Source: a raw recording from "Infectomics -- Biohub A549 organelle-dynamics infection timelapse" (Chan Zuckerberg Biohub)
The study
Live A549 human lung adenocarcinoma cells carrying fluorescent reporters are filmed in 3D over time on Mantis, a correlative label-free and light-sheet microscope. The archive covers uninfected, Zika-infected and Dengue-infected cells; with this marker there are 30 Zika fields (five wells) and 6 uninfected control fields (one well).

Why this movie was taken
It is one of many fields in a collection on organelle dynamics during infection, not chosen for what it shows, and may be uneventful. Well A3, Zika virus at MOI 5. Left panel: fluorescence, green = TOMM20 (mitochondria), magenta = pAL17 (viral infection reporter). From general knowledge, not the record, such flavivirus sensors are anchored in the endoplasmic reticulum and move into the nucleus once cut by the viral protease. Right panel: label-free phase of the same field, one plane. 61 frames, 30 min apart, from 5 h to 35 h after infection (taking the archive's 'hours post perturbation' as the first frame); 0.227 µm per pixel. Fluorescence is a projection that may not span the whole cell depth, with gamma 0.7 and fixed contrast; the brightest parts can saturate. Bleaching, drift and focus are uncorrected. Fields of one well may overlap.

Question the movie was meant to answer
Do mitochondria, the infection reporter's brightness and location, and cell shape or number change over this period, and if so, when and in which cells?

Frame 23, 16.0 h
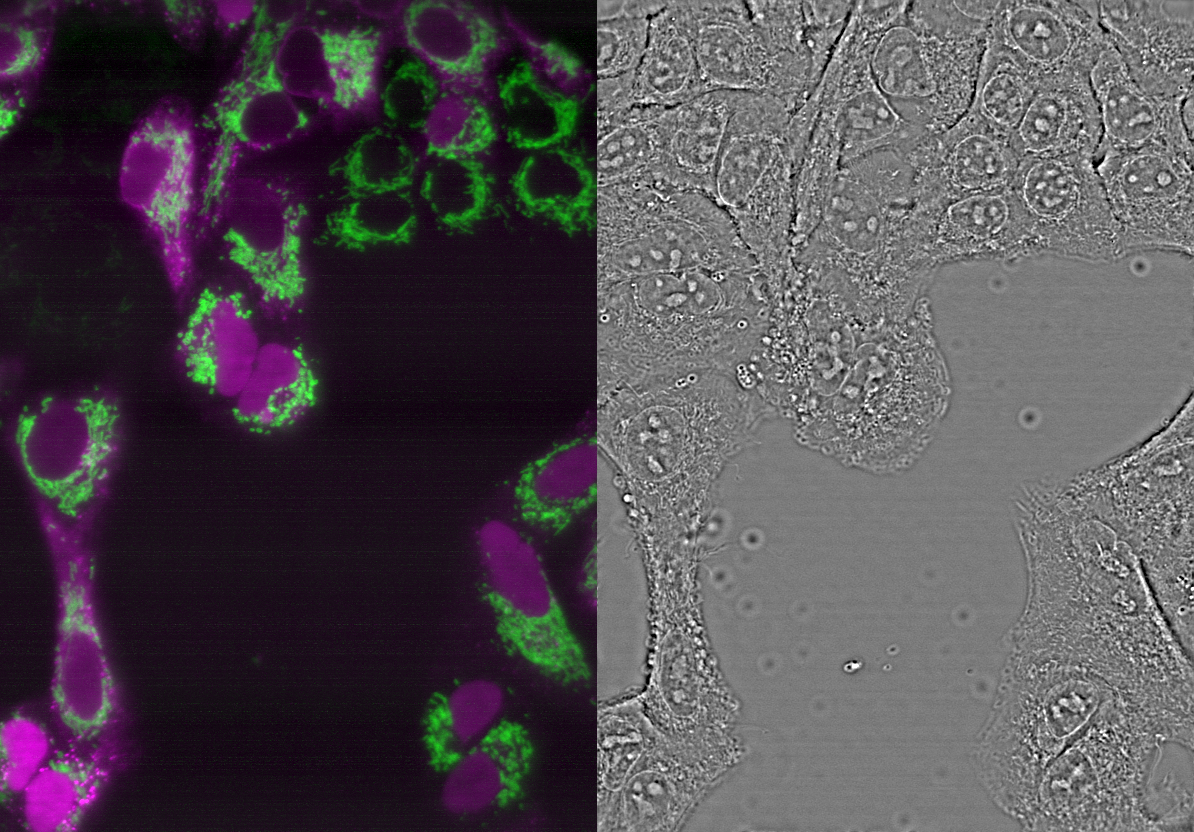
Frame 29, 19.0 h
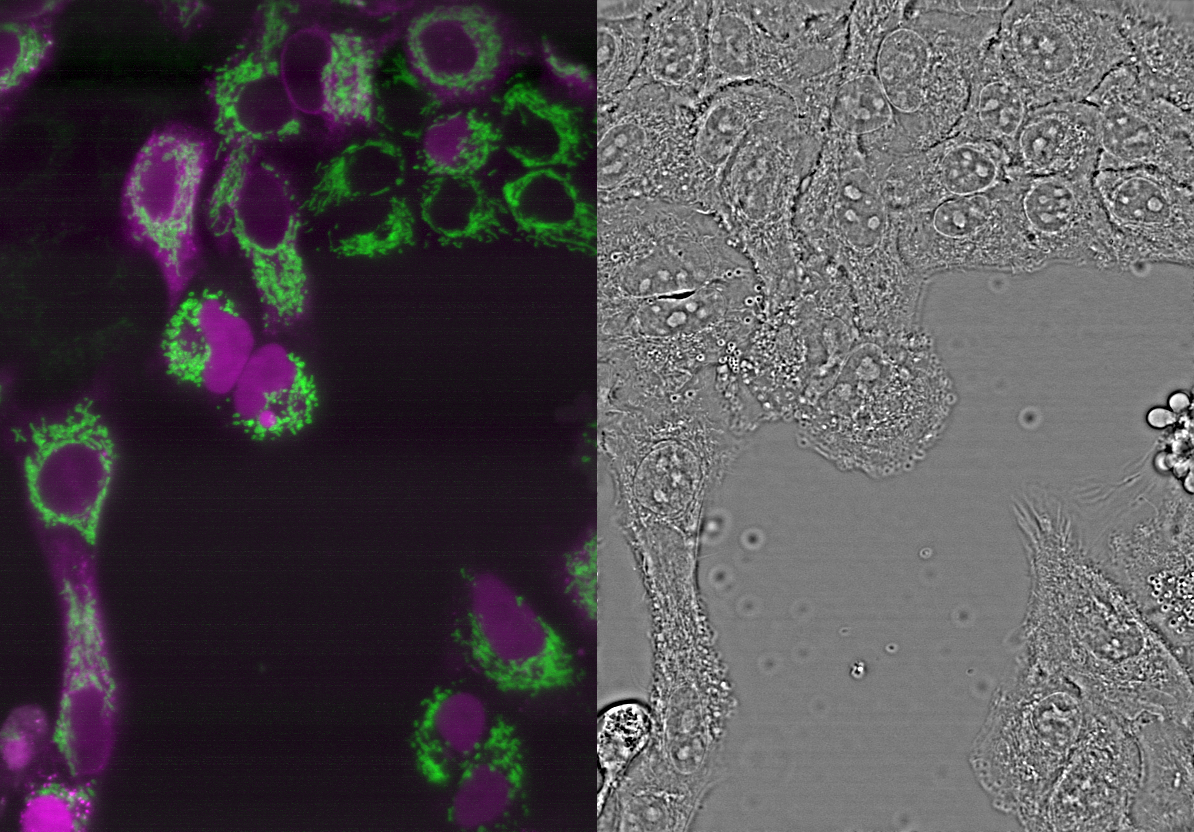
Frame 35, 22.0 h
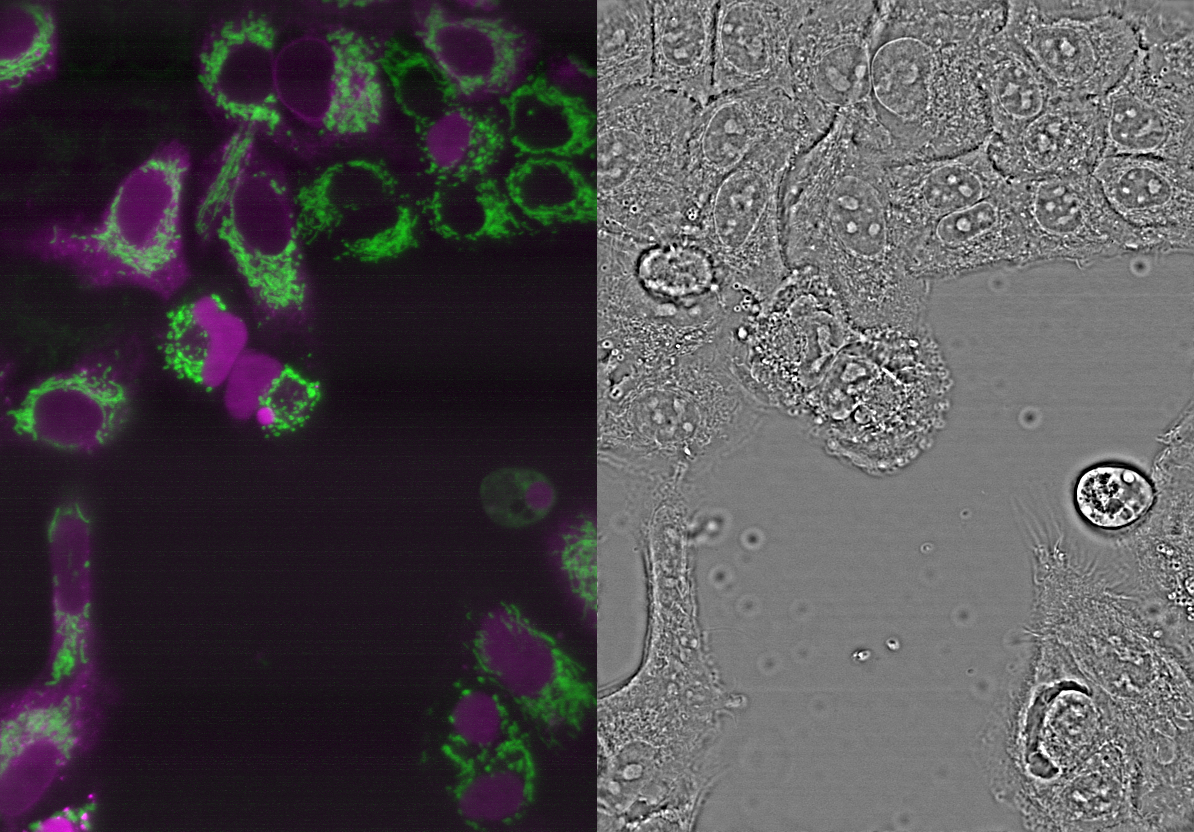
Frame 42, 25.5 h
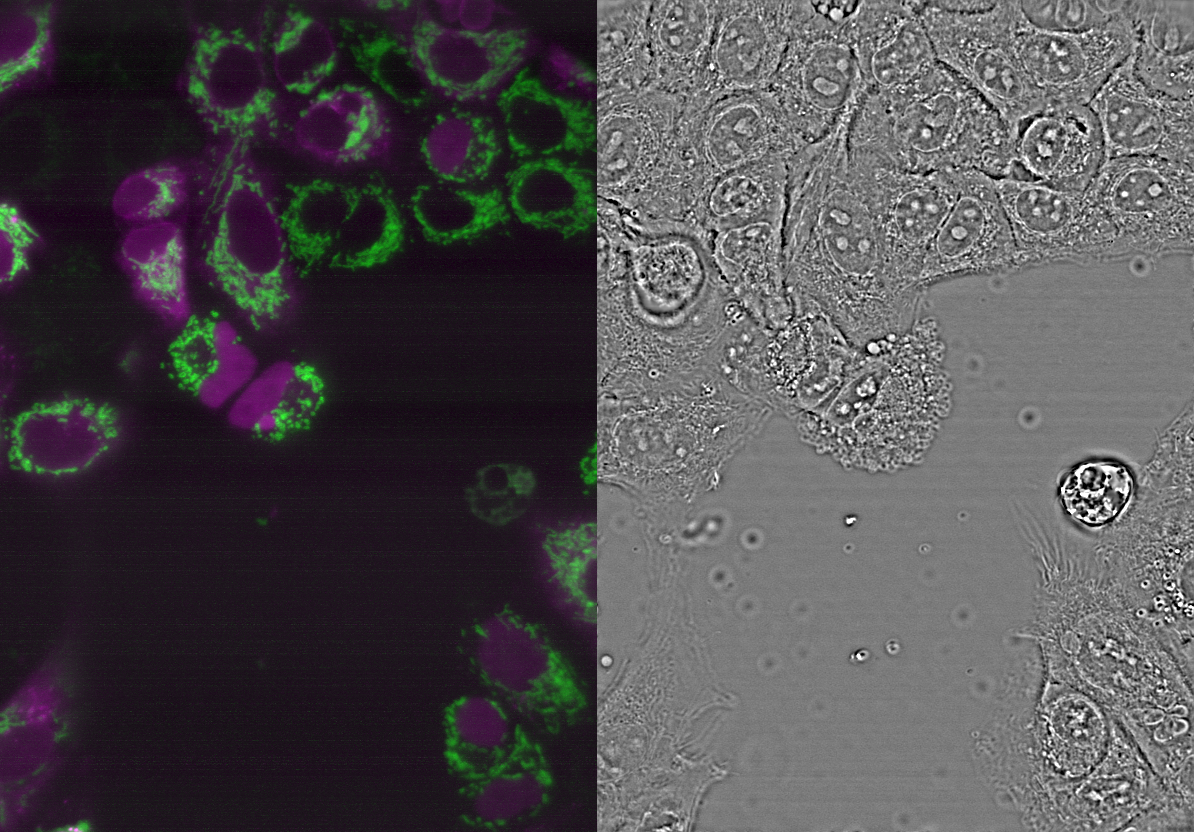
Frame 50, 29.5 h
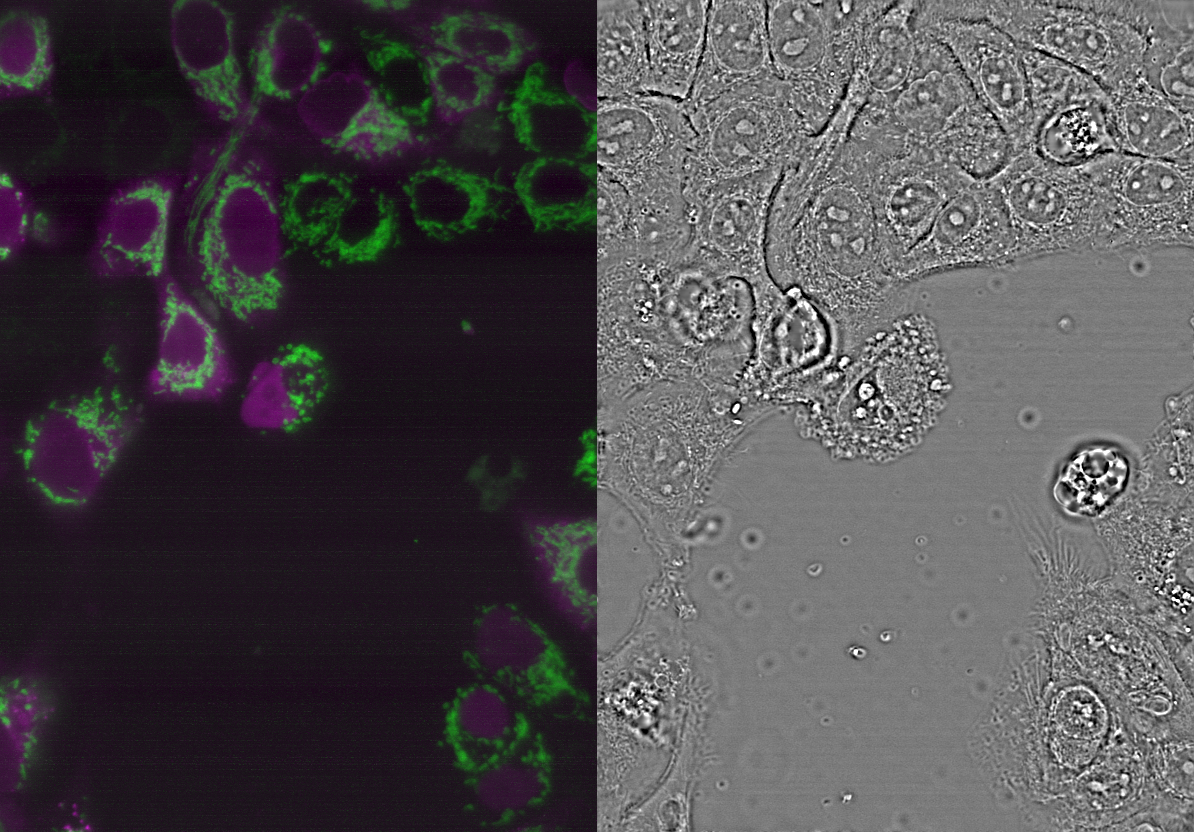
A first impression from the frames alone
Neighbouring cells build mirror-image mitochondrial rings around nucleus-denting cytoplasm. Seen: after their pAL17 becomes mostly nuclear, both cells develop short, beaded mitochondria surrounding a rounded cytoplasmic zone that indents the nucleus. The nuclei press together and the two zones lie on opposite, outer sides. The upper nucleus becomes budded and then lobed before death at about 28 h. Known: flaviviruses gather remodelled ER beside the nucleus. Inference: the zones are probably replication compartments displacing mitochondria and deforming nuclei, but an aggresome, an enlarged Golgi or centrosome region, or general stress could look similar.

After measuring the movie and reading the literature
Mitochondria ring a nucleus-denting zone in some cells
In two neighbouring cells of a Zika-treated well, and in a minority of other cells whose infection reporter has moved into the nucleus, short mitochondria surround a mitochondria-poor zone beside a flattened or dented nucleus; this resembles the known Zika replication compartment, but nothing in the film identifies the zone, and the mirror-image layout is not specific to infection.

What cannot be tested comes first. No viral, ER, Golgi or lamin marker is filmed, and the 3D stack is not available, so neither the zone's identity nor a closed mitochondrial shell can be shown.

What is seen is in two cells. Two A549 cells at a sheet's edge start apart, with the infection reporter among their mitochondria. By about 13-15 h the reporter is mostly nuclear, and the cells meet. Their mitochondria become short and leave a rounded area next to the nucleus. The TOMM20 deficit at its centre reaches 0.84 by 19 h in the upper cell and about 0.8 by 21.5 h in the lower, lasting to about 27 h. The zone holds scattered mitochondria and granular cytoplasm. Both nuclei are flattened or dented there; the upper one becomes lobed and its cell dies at about 28 h. Bleaching or focus does not explain this, since a neighbour in the same frames keeps longer mitochondria. A projection effect is less likely than not but remains possible.

It is a minority feature. In masked crops at 25 h, 6 of 30 automatically chosen reporter-nuclear cells scored as ringed against 0 of 22 control sites (p=0.03); one of the six was a wrong call, leaving 5 of 29 (p about 0.06). Reporter-cytoplasmic cells gave 0 of 13, not significantly different. The five are in wells A4 (3 of 9) and B4 (2 of 10); B3 has one case by eye only. All controls come from one well, sites were chosen differently in the two groups, and two automated scores failed to separate Zika from control. The link to infection is therefore suggestive.

The mirror claim does not hold as specific. The upper cell's mitochondria first faced the lower cell and later lay on the far side. Uninfected abutting cells also carry theirs on outer sides.

The most likely cause is the known Zika replication compartment, about 60%. The nearest paper opened shows a toroidal ER viroplasm with a bean-shaped nucleus by 24 h in astrocytoma cells; in A549 a one-sided, aggresome-like cluster forms by 30 h, and mitochondria gather close to Zika factories in electron micrographs. Against it, that viroplasm is in 79% of infected cells, while rings here are in about 17% of reporter-nuclear cells, and reporter in the zone falls. A stressed Golgi-centrosome region is the main rival.

What is left as new is small: the live order of reporter cleavage, then mitochondrial clearing, in two cells. Blinded scoring of the 3D stacks across all fields, with NS3 and ER staining, would decide it.

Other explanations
1. Enlarged Golgi or centrosome region from general stress or approaching death: about 25%. For: the upper cell dies within about 10 h of its ring, a B3 cell with a zone also dies, most reporter-nuclear cells lack it, and one-sided mitochondrial packs against flattened nuclei are common in controls. Against: 0 of 22 control sites had a clear ring; an A4 cell keeps its ring from about 17 h to 34 h without dying.
2. Aggresome: not separable, since the A549 study calls the Zika clusters aggresome-like.
3. Mitochondrial fragmentation with chance clearing: about 8%. Against: the hole persists about 8 h in both cells.
4. Projection or limited depth, for example a nuclear lobe or neighbour above or below excluding mitochondria: about 7%. Against: a distinct granular area in single-plane phase; not excluded, because the stack is not available.
Mirror symmetry: uninfected abutting cells also pack mitochondria outwards, as do infected-well cells without nuclear reporter. One pair here (n=1); contact or chance is enough.

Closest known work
Nearest: PMC8699624 (opened by passages). Zika forms a compact, mostly toroidal ER viroplasm beside the nucleus by 24 h and the nucleus is typically concave and bean-shaped. Same: place, time, nuclear dent. Differs: SNB19 astrocytoma cells, fixed; no passage on mitochondria found.
PMC13288479 (opened by passages): in A549, Zika and West Nile replication vesicles cluster on one side of the nucleus in a vimentin cage by 30 h; mitochondria condense and colocalise (West Nile). Same line and asymmetry; differs in fixed cells and no clear core.
PMC5915449 (opened): electron microscopy, mitochondria gathered close to Zika factories in Vero cells; no ring or time course described.
PMC10754076 (opened): live imaging of Zika ER clusters converging beside the nucleus; no mitochondria passage found.
PMC7708840 (opened): crescent of dense ER around a perinuclear region.
PMC7381349 (opened) and PMC7785723 (abstract only): mitochondrial fragmentation in Zika infection.
PMC13517270 (opened): NS3 drives a similar compartment. PMC9640912 (opened): ER-anchored reporter moving to the nucleus, in dengue.
Left as new: only the live order (reporter nuclear, then mitochondria clear to a rim), in two cells.

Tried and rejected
Went against the reading: hand-picked patch hollowness at 25 h did not separate reporter-nuclear cells (0.67, n=15) from controls (0.53, n=19), p=0.13; against reporter-cytoplasmic cells (0.43, n=13) p=0.04 (picks unmasked, often scoring nuclear edges). Whole-field ring detector: 39-59 hits per control frame against 19-43 per Zika frame at 25 h, because nuclei and gaps qualify; it cannot discriminate.
Masked scoring: strict 6/30 against 0/22, p=0.033; without the wrong a check, p about 0.06; loose 10/30 against 1/22, p=0.016 (before the same correction). Limits: one scorer who had seen the fields; control sites mostly hand-picked one-sided patches (19) with 3 automatic; infected sites automatic; cells within a field not independent; one control well. The finding pair was merged into one badly centred crop by the automatic segmentation, so it was not counted as a ring and the scoring lacks that positive control.
Nuclear segmentation by threshold and watershed merged or mis-split the pair; mixture splitting still failed in several frames.
Literature searches for mitochondria ringing a flavivirus compartment returned no exact match.

